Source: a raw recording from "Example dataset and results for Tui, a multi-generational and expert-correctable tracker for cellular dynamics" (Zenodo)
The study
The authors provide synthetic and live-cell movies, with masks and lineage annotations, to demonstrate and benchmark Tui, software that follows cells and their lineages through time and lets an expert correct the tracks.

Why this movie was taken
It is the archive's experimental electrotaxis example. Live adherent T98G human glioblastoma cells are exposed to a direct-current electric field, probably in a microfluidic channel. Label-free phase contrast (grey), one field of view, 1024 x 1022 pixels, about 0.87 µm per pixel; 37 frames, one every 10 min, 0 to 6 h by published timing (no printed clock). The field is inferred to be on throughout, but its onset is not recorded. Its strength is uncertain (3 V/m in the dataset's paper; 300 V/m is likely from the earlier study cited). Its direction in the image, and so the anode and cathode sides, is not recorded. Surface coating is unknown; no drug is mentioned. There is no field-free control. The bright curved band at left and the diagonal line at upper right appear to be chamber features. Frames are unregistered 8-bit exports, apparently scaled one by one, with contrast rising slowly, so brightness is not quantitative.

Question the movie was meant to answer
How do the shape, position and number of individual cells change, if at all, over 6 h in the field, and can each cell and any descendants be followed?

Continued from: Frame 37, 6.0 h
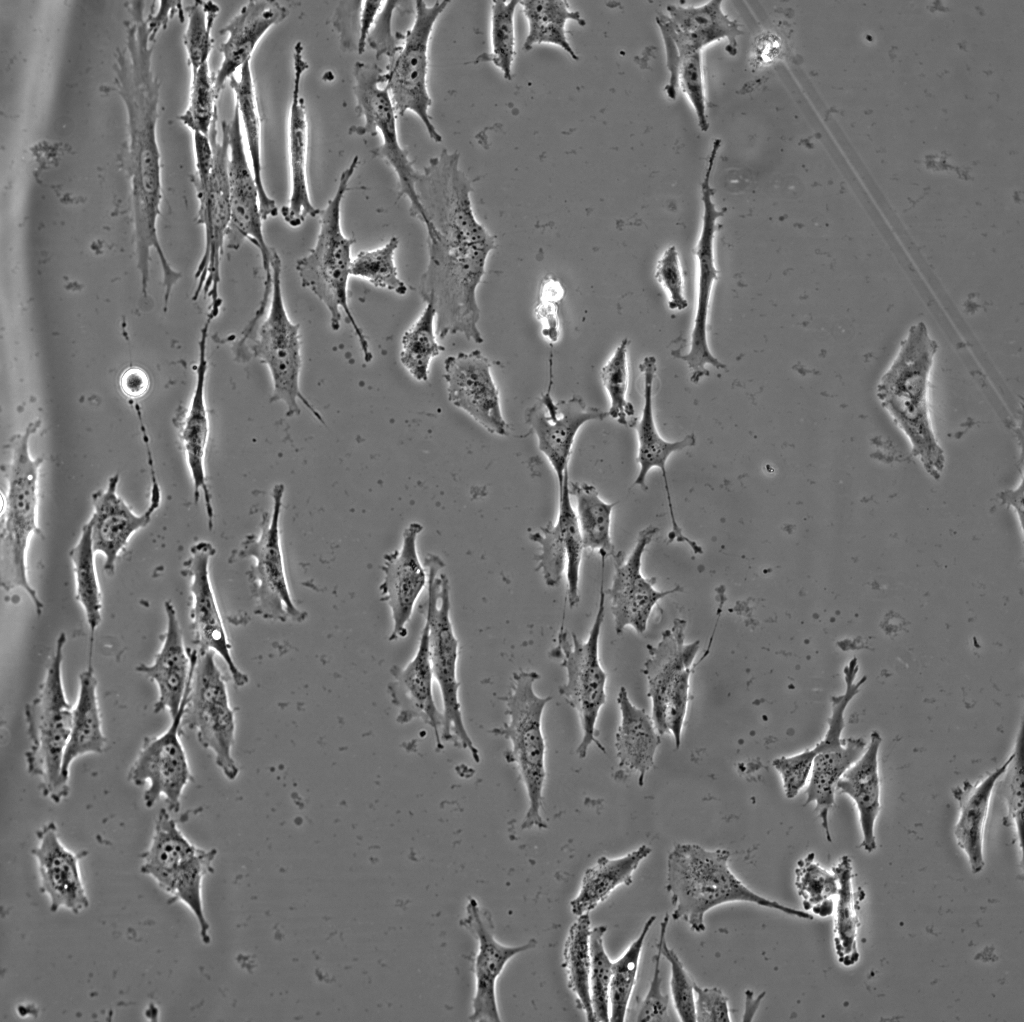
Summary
T98G cells move by coupling actin-driven lamellae to adhesion and actomyosin contraction. At 0 h they were spindles, stellate cells and broad sheets without a common axis. Many then withdrew side arms and narrowed roughly parallel to the curved chamber edge. On an orientation score where −1 means fully parallel to that edge, the field of cells went from about 0 at 0 h to −0.2 at 0.8 h and −0.5 at 2.5 h, then levelled near −0.67 from 4.5 h. From about 3.2 h many advanced sideways, with a lamella facing the edge and a smooth opposite margin. Of 18 cells followed throughout, all ended nearer the edge, by a median of about 70 µm; the farthest went about 160 µm and one vacuolated cell about 135 µm, while debris stayed put. Drift toward the edge was already visible in the first 2 h. Rear adhesions often released late, stretching tails into beaded threads at 4.5–5.5 h.

Polarity stayed reversible. The two daughters of the 2.8 h division diverged: the upper first spread outward, then turned edgeward after 4.0 h, while the lower opened a lamella outward by 5.2 h. The multinucleate cell at far right barely moved.

Meanwhile, six clear mitoses cleaved at about 0.3, 2.0, 2.8, 3.7, 4.0 and 4.2 h. Daughters blebbed, respread and often polarized. A lower-right cell divided late, by about 4.3 h, after more than an hour round; the upper-right contracted cell probably died.

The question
The movie answers this partly. Shape and position change clearly: compare 0 h with 2.5, 3.5, 4.8 and 6.0 h for narrowing, shared orientation and edgeward travel. Divisions add cells, but probable death and traffic across the field boundary prevent a reliable net count by eye. Many cells and daughters can be followed at 10-min spacing. Crowded upper-left cells, fragmented-looking mitoses and the final beaded cluster remain ambiguous, and expert correction would help there. In earlier microfluidic work, T98G cells at 300 V/m moved toward the anode and turned their long axes across the field over 6 h (PMC7332302). The elongation across the direction of travel seen here matches that response and would make the chamber-edge side the anode side, but that is an inference. Unknown field direction and onset, possible edge effects and no field-free control mean this movie cannot attribute the bias to the field.

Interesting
1. The central round cell stayed round for about 2 h, then from 2.3 to about 4.5 h repeatedly threw out and withdrew large blebs, and flattened by 4.8 h without clear daughters. This could be mitotic slippage, which competes with death in arrested cells (PMC3006339), or recovery from injury; my confidence is low to moderate. Histone and cyclin B reporters would distinguish them, and DNA content would show whether it became tetraploid.

2. Several mitotic cells cleaved along residual tails or retraction fibres, suggesting that old adhesions help orient the spindle, as shown in cells on adhesive micropatterns (PMC4910015). Confidence is moderate, because the mother's shape and the field axis are confounded. Cutting fibres by laser, or rotating the field relative to adhesive micropatterns, would separate these cues.

3. The two daughters born at 2.0 h stayed small and moved little from 2.5 to 6.0 h, whereas the first pair migrated within about 1.5 h of dividing and the 2.8 h sisters polarized in opposite directions. Size, adhesion or cell-cycle state may govern responsiveness. The observation is fairly secure, but the cause is a guess. Tracking many sister pairs with adhesion and cell-cycle reporters, with and without field, would test it.

